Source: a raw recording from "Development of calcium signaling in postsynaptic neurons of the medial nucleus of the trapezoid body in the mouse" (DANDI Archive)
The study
The MNTB is a relay of glycinergic neurons in the auditory brainstem, each driven by a giant glutamatergic synapse, the calyx of Held. The authors image calcium in brainstem slices from mice aged one day to three weeks, spanning hearing onset at about day 12, while giving receptor agonists or trains of electrical stimuli, to ask how signalling through these receptors compares across ages.

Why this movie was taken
It is one of many recordings, not picked for its content. AMPA, an agonist of AMPA-type glutamate receptors, was applied to a slice from a female mouse at postnatal day 7; time and dose are not stored. Widefield fluorescence of GCaMP (brighter when calcium rises). Left: fluorescence at fixed contrast, not bleach-corrected. Right: change from the first 40 s, roughly bleach-corrected; dark grey is none, black -586%, white +1758%. These ranges are very wide, so modest changes may hardly show. Motion is uncorrected; paired light and dark edges suggest movement, and uniform shifts or bands may be optical. 100 frames, about 6 s apart, 0 to 595.1 s; every second raw frame, pixels binned 4x4. Scale not recorded; orientation may be rotated or mirrored.

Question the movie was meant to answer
Does fluorescence change during the recording with AMPA, when and where, and does any change look like calcium in cells or like movement, bleaching or an optical effect?

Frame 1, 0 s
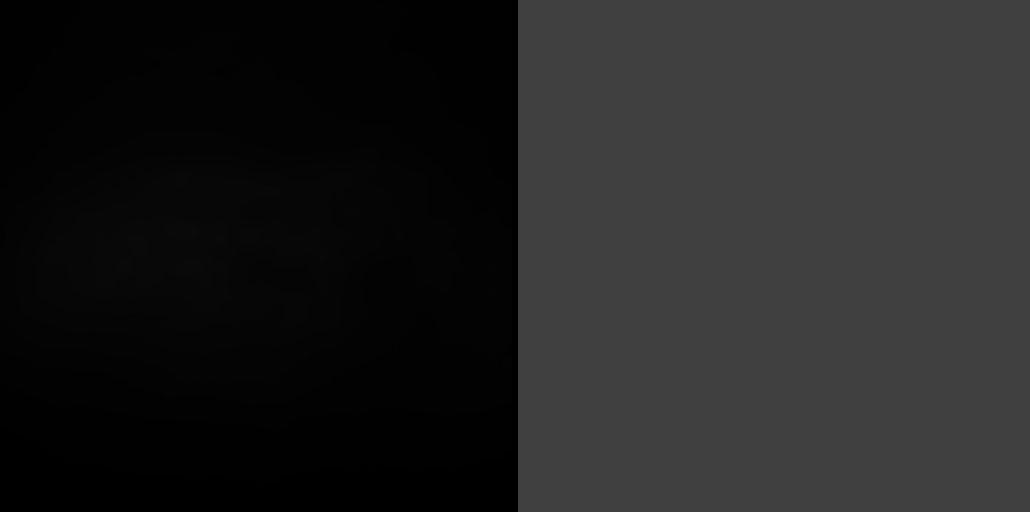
The MNTB neurons in this slice, from a mouse about five days before hearing onset, appear to be at rest with low calcium. GCaMP gives only a faint, diffuse glow, strongest in a broad band across the middle of the field. That band probably marks where labelled cell bodies and neuropil are densest, though uneven illumination could contribute, and single somata can barely be told apart. The change map is flat, as expected inside its own baseline period, so it cannot exclude small spontaneous transients.

Each principal neuron is a round glycinergic cell gripped by one calyx of Held, whose glutamate opens AMPA receptors and drives spikes that are relayed as inhibition to other auditory nuclei. In other work, synaptic AMPA receptors here before hearing onset are mostly GluA1, with almost no GluA2, and so pass some calcium themselves (PMC6961283). Bath AMPA bypasses the calyx and acts on receptors all over the cell. Calcium could then enter through those receptors and through voltage-gated channels opened by depolarisation, while pumps, exchangers and mitochondria work to remove it. The experiment asks how large that load is and whether the cells clear it. The change scale is so wide that one grey step is roughly 9%, so a modest but real response could look almost flat.

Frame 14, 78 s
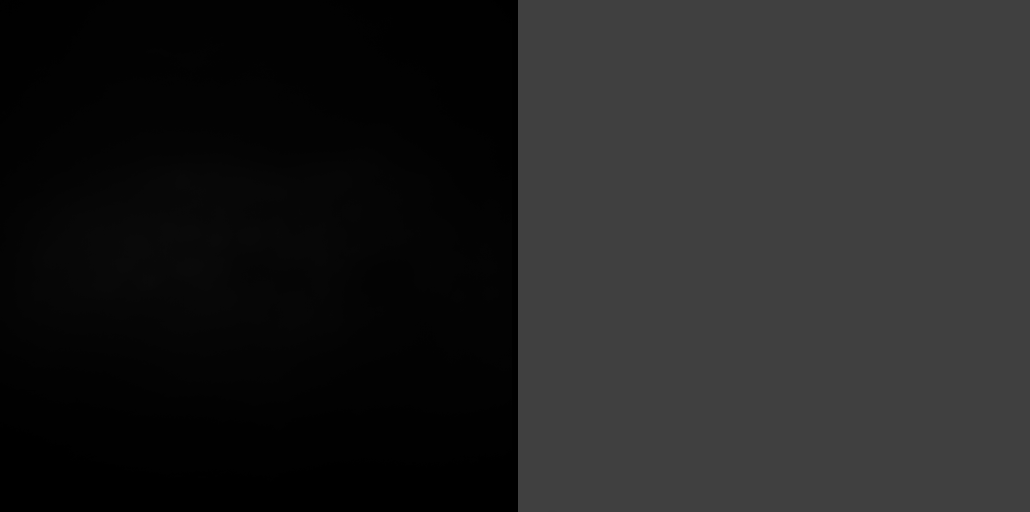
The MNTB neurons show no calcium response over these 78 s: the faint GCaMP glow keeps the same level and the same central band, and the change map stays flat beyond the 40 s baseline. That steadiness means the cells are holding calcium low, with extrusion matching whatever leaks in, and that no large AMPA-driven load has arrived. Either the agonist has not yet reached the tissue or its effect is still too small to register; the application time is not stored, so the frames cannot separate these.

A quiet map does not mean silent cells. In other work, calyces before hearing onset fire spontaneous bursts in vivo, but slicing removes the cochlear drive, and any brief residual transients would probably be lost between samples about 6 s apart and under this wide scale. The glow shows no obvious fading, so bleaching is slight at most, and no paired edges suggest movement.

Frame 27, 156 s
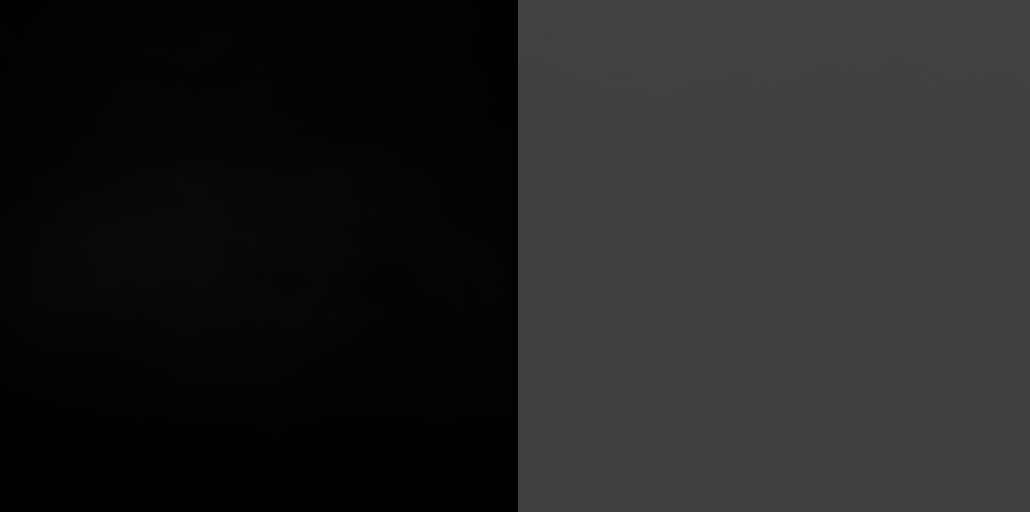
Tissue beside the MNTB begins to brighten at 150 s, the first change that looks like a response to AMPA. Through 144 s the change map stays flat. At 150 s the dim tissue beyond one side of the labelled band lightens, and by 156 s the rise there is about 15%, with a weaker rise reaching the band's near edge. Most of the nucleus has not changed yet.

Agonist reaching that side first would depolarise cells there and let calcium in through AMPA receptors and voltage-gated channels. Other AMPA recordings in this dataset, including one from the same animal, also brighten between about 144 and 215 s, often most outside the nucleus, which makes a chance drift unlikely. Which cells there carry GCaMP is not recorded; neurons, their processes or glia are all possible.

The rise is smooth and does not outline somata, and its front lies nearly straight across the field. A change in light or solution at the drug switch could therefore contribute, inflated in percentage terms where resting fluorescence is lowest. The direction of spread in the next samples should help to tell.

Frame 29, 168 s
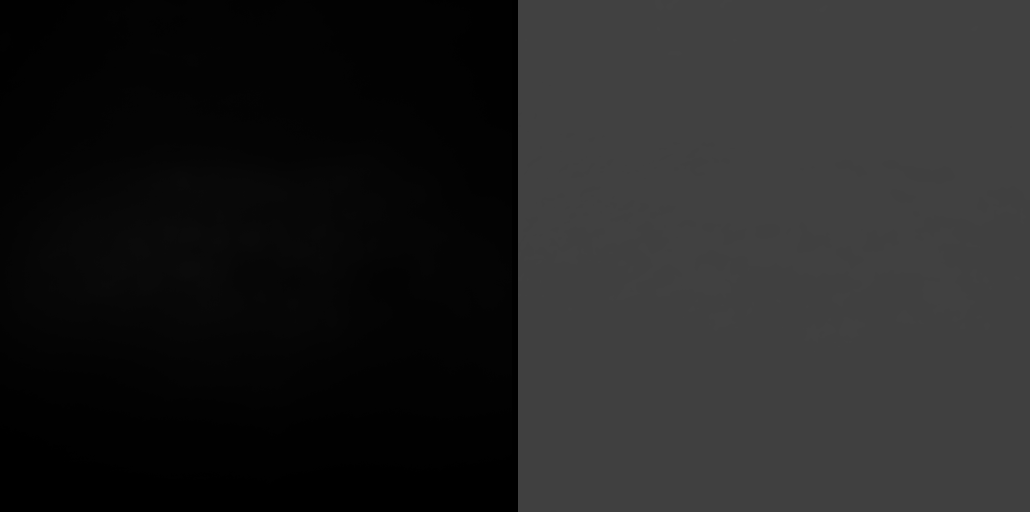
The brightening now spreads into the MNTB, as expected if AMPA is diffusing across the slice and calcium is rising in one region after another. By 168 s the rise covers the band's near edge and almost half of the band itself, at about 5%. In the dim tissue where it began it has fallen from about 15% to 9%, though a brief flicker shared by both margins accounts for part of that drop.

Within the band the rise is broken into patches, and many soma-sized spots gain only about 2% where the tissue around them gains about 5%. The signal is therefore mostly outside the best-labelled somata: in neuropil, in out-of-focus cells, or in other cells between them. Bath AMPA also raises calcium in some astrocytes elsewhere (PMC5359673), so the signal need not be neuronal.

A little diffuse light added everywhere would also be a smaller fraction of a bright soma's fluorescence. But even the added light itself is less over the spots than around them, and it peaks later in the band than beside it, so one uniform flash does not explain it. Slight movement starting now may blur the spots and exaggerate this difference.

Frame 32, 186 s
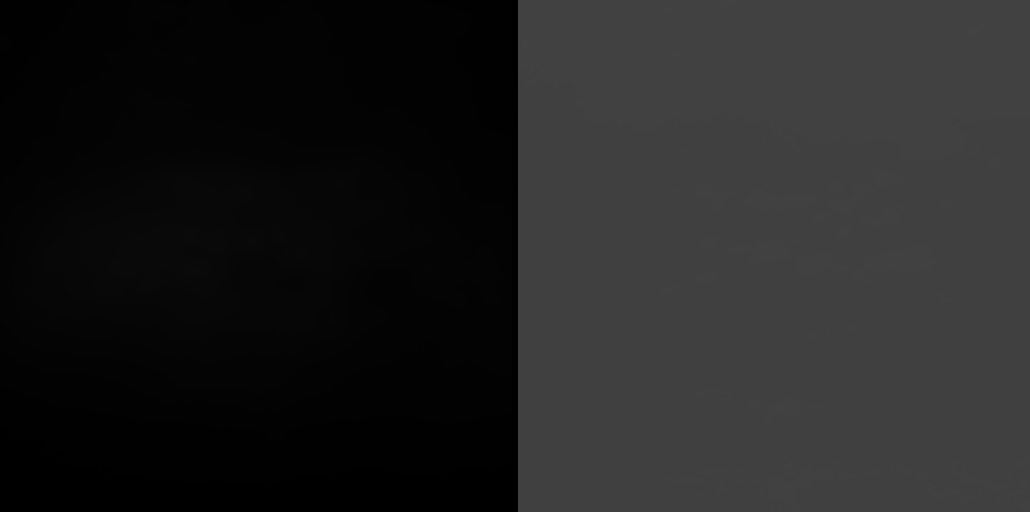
The response crosses the MNTB and then falls away. At 174 s it is most widespread, with the band about 5% above rest and a weak rise of a few percent reaching the tissue on the far side. By 186 s most of the band has returned close to its level before the rise, while the dim tissue where it began is still clearly raised.

This order, near side first, nucleus next and far side last over some 24 s, fits agonist arriving from one side. Within the nucleus the rise is more than half its peak for only about 24 s. If it is calcium, pumps and exchangers are clearing it soon after entry slows, because AMPA receptors desensitise (in other work, strongly: PMC6754398), the cells respond only briefly, or the agonist is already passing. The application time is unknown, so the frames cannot choose.

The principal cells' somata still do not stand out as a bright population, so their load is small or hidden by out-of-focus light. A light or solution effect at the drug switch remains possible without a vehicle control.

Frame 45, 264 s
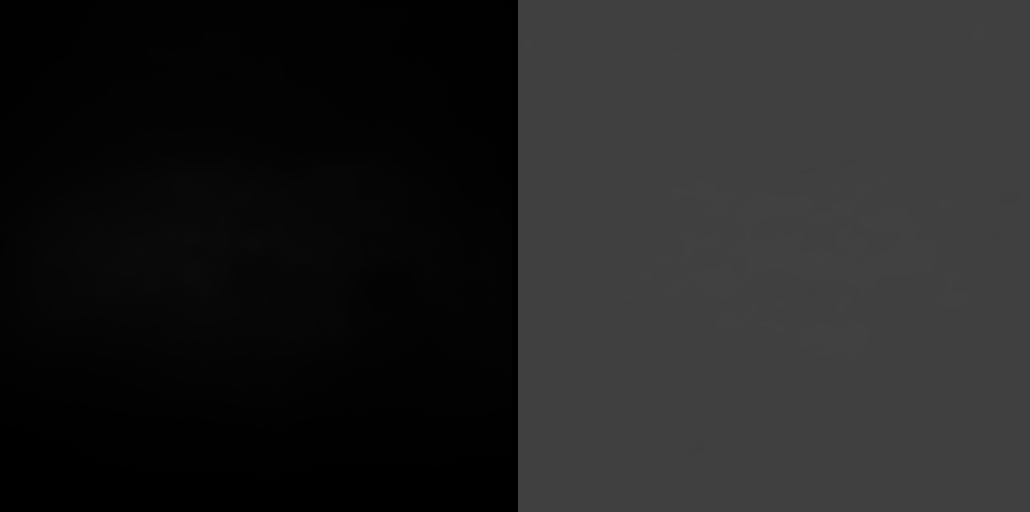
The tissue beside the MNTB slowly recovers. The dim region that brightened first fades from almost wholly raised at 186 s to about a quarter raised by 234 s, slower than the nucleus did. That slower decline could mean more lingering agonist, slower calcium extrusion, or different responding cells. After that the margins mainly flicker from sample to sample.

Within the band, lighter patches recur in much the same places, cover about 10% of it after the response, and reach nearly a quarter by 258–264 s. Over this time the somata have shifted by about a quarter of a soma's width, away from the side where the rise began. Brighter tissue moving over dimmer tissue would give such fixed, irregular patches without any calcium change.

A faint brightening of about 1% across the band near 258 s could be a small rise in resting calcium, but it is too weak and uniform to assign to cells. No round somata rise abruptly, so there is no second, strong depolarisation of the principal cells.

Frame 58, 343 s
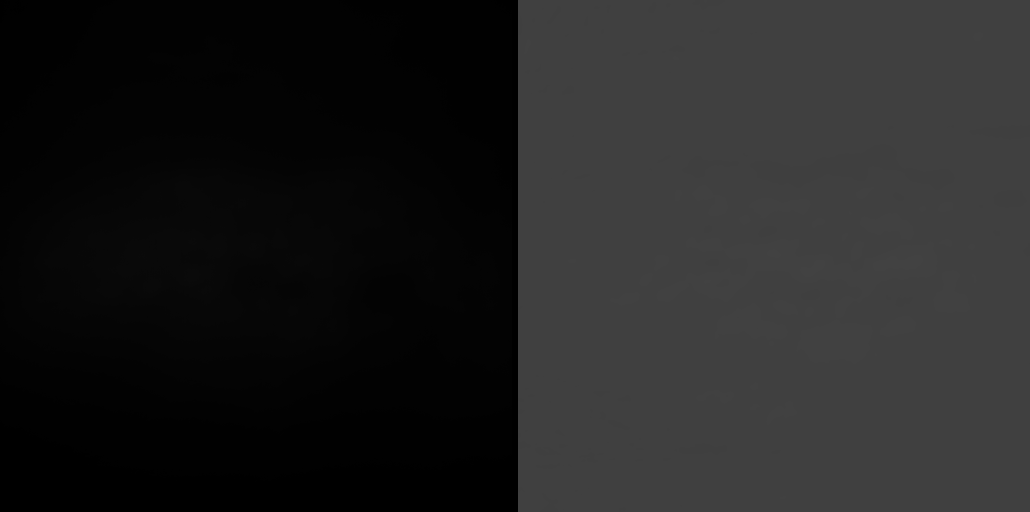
The MNTB neurons show no new response to AMPA through 343 s, and slow tissue or focus drift now explains the weak pattern better than calcium entry does. The lighter patches keep roughly the same places within the band from 264 s onward. Thin darker strips, barely present at 270 s, grow along one edge of the band and cover about a quarter of it by 343 s. The GCaMP glow itself barely changes.

The darker edge is the one facing the side that responded first. The somata have by now moved away from that side by more than a third of their width, so dim tissue is sliding over what was bright. Agonist-driven entry through AMPA receptors and voltage-gated channels should brighten the cells without this growing darker counterpart. A local fall in resting calcium or uneven bleaching could also darken the edge, but neither would move the somata.

The slow growth of patches in the band therefore need not be a rise in resting calcium, although a small one could be hidden beneath the drift.

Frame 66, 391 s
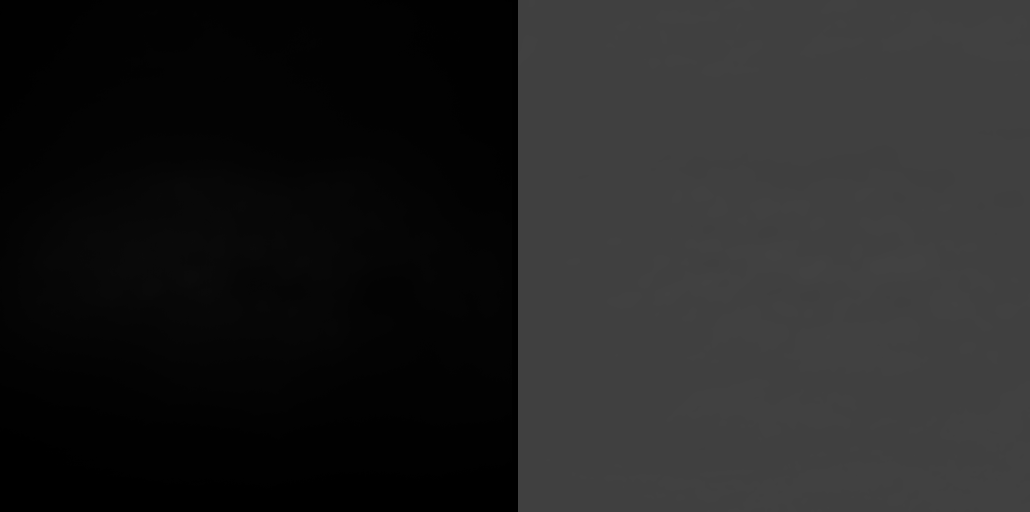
The MNTB neurons show no new AMPA response through 391 s. The GCaMP glow keeps its level and central band, so nothing suggests a large calcium load that the cells are failing to extrude.

The slice has not settled: the somata creep on, to nearly half their own width from where they began. The lighter patches in the band spread slightly, and the darker strip along its near edge grows a little. Lightening along the far margin also becomes more frequent, as bright tissue slides that way. Calcium entering through open AMPA receptors should brighten cells without a matching loss on the opposite side, so movement fits better. A few small dark spots within the band also persist, perhaps at somata, but darkening is the wrong sign for calcium entry.

The margins still flicker by about one grey step between samples, weakening at 385 s and returning at 391 s. Both margins change together while the centre does not, so this is more likely light than neuronal activity. A modest, sustained calcium rise could still be hidden.

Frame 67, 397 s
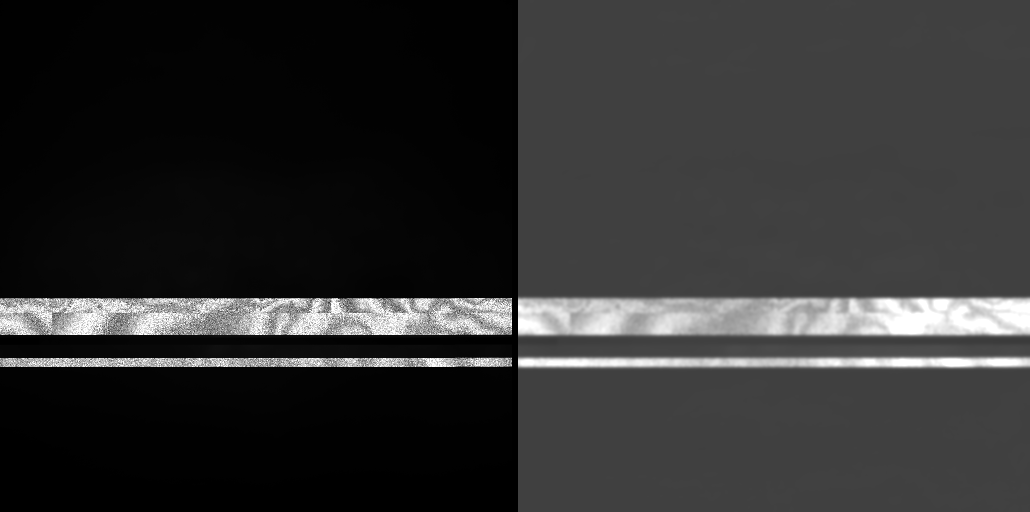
The MNTB neurons have not suddenly responded to AMPA at 397 s. The brilliant strips that appear in this one sample are almost certainly corrupted camera data, not calcium. They run the full width of the field with perfectly straight edges, while tissue above and below them keeps its dim resting glow and a nearly flat change map. The narrow gap between the strips is altered too, in flat-edged rows that are first too dark and then about twice too bright. Calcium entering through AMPA receptors and voltage-gated channels would fill round somata and their dendrites, and agonist diffusing through the slice would not stop at a straight line. The swirls inside the strips do not outline cells either; they are probably the smooth tissue glow scrambled by misread pixel values.

Outside the strips, the cells show no sign of a large calcium load. This fault probably set the very wide display range, so the modest rise near 150–186 s was compressed to one or two grey steps.

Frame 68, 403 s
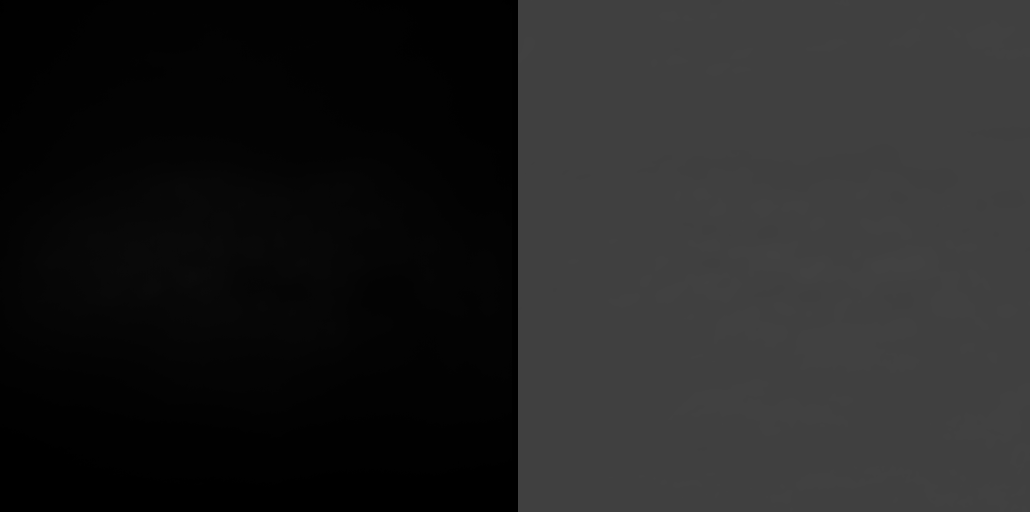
The MNTB neurons are back at the same dim resting glow at 403 s, with no trace of the brilliant strips, which supports reading those as a one-sample data fault. The speed of recovery alone would not prove this, because GCaMP can dim within seconds once calcium is cleared. But bath-applied AMPA washes out of a slice slowly, so neurons driven that hard should still be depolarised and loaded with calcium 6 s later. Tissue that lay under the strips now matches its neighbours.

The change map again shows the weak lighter patches within the band and the darker strips along its edge, the strips slightly more extensive than before the fault. That fits the continuing slow shift of the tissue better than a new calcium rise. Beyond the small, brief rise near 150–186 s, the principal cells show no AMPA-driven load, though a modest one could still be hidden by this scale.

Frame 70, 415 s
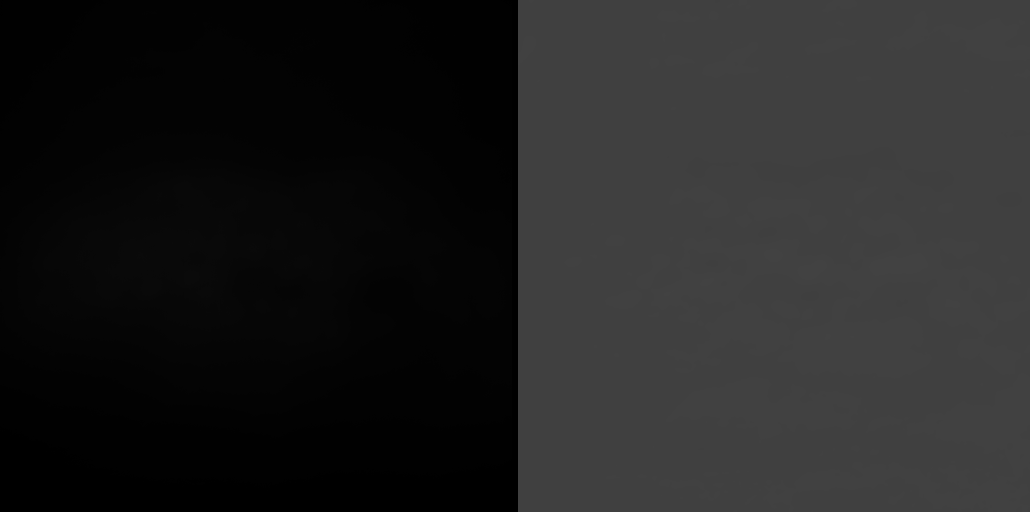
The MNTB neurons show no clear new response to AMPA between 403 and 415 s. On the change map the lighter patches grow from about a fifth to nearly a third of the band, while the darker strip along its edge shrinks by about a third. The labelled band as a whole brightens by only 1–2%, and no round somata emerge. A small shared rise in calcium is possible, but a slight change in light or focus would brighten the patches and shrink the strip together in this way.

The glow has now stayed close to its resting level for two more samples after the corrupted one, so that fault left no lasting effect and did not mask the start of a large, sustained response. If the rise near 150–186 s was the response to AMPA, the cells have since held their calcium low. In other work, AMPA receptors desensitise strongly under steady agonist (PMC6754398), which can leave only a small maintained current; agonist washing out would look the same.

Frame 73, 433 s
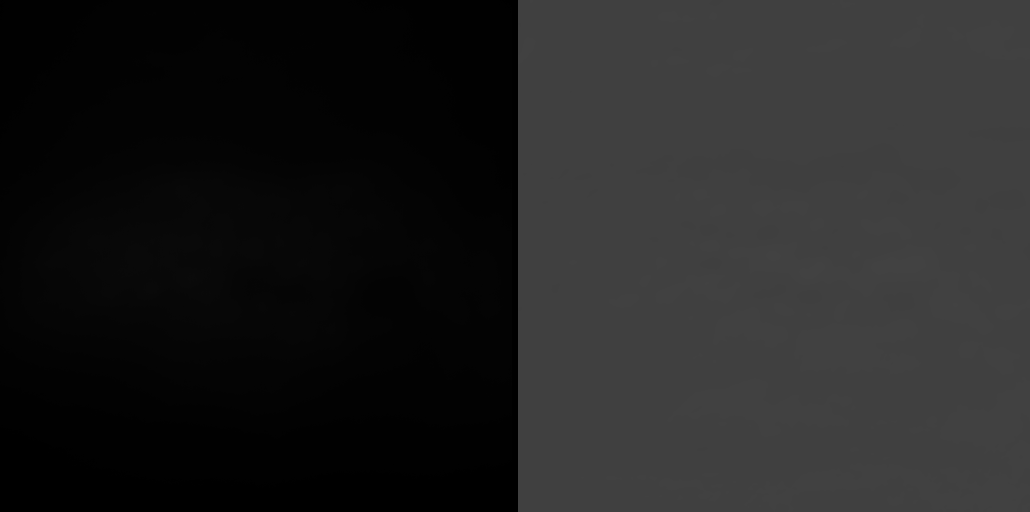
The MNTB neurons show no new AMPA response through 433 s, and their GCaMP glow dims by only 2–3%. The lighter patches that had spread slightly by 415 s thin out and break up again, so that spread was brief and not the start of sustained calcium entry.

A few compact darker spots within the band are clearer at 427 and 433 s, and the darker strip along its edge lengthens to cover well over a third of that edge. Some spots could be somata, but a cell whose AMPA receptors and voltage-gated channels were letting calcium in should brighten. A small fall in resting calcium is possible, yet the somata are still creeping the same way, now by about half their width, and this explains spots and strip together more simply. Nearly all of this still spans about one grey step, so calcium in the principal cells appears steady, although a modest change in either direction could be hidden.

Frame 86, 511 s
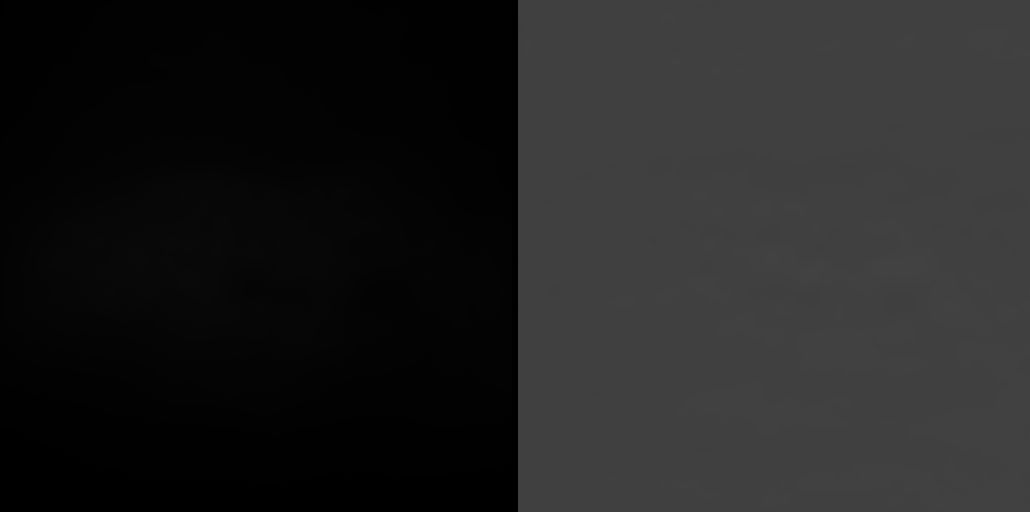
The MNTB neurons show no new AMPA response between 433 and 511 s: their GCaMP glow stays close to its resting level. The lighter patches remain, and the darker edge strip lengthens slightly as the tissue goes on shifting, to about two thirds of a soma's width. At 487 s the dim tissue on both sides of the field darkens faintly in a mottled way, more on one side, and this has gone by the next sample, 6 s later. Such one-sample flicker, shared by opposite margins, suggests background light or rounding more than cellular calcium.

One compact, perhaps soma-sized dark spot within the band persists throughout. Tissue moving past a fixed point can darken it steadily, so the spot fits drift better than changing calcium, though a cell with lowered resting calcium cannot be excluded. In other work, neurons overloaded by glutamate agonists can swell and lose calcium control after a delay; no spreading rise suggests that here. Any load from the small rise near 150–186 s appears to have been cleared.

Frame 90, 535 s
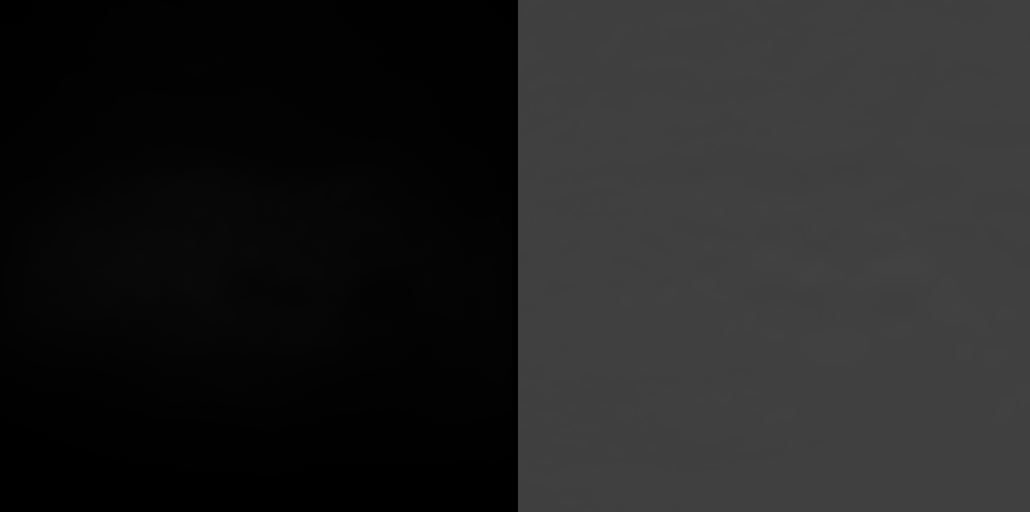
The MNTB neurons still show no calcium rise attributable to AMPA through 535 s. What little changes goes the other way: from 529 s the lighter patches in the band thin, several darker spots there become clearer, and at 535 s a faint mottled darkening appears in the dim tissue on both sides. The labelled band dims by only 1–2%.

A fall shared by labelled band and dim surroundings is unlikely to be neurons extruding calcium, since that should be strongest in labelled cells that had first been loaded. A slightly lower background or imperfect bleach correction, crossing one grey step, fits the margins better, as with the similar episode at 487 s. Within the band, continued movement adds to it: the somata are now shifted by about three quarters of their width.

The most persistent dark spots lie along the trailing side of dim gaps in the resting glow, perhaps vessels or unlabelled tissue, with lighter patches where each gap used to be. Gaps sliding with the tissue would do exactly this, so a cell with lowered calcium is less likely.

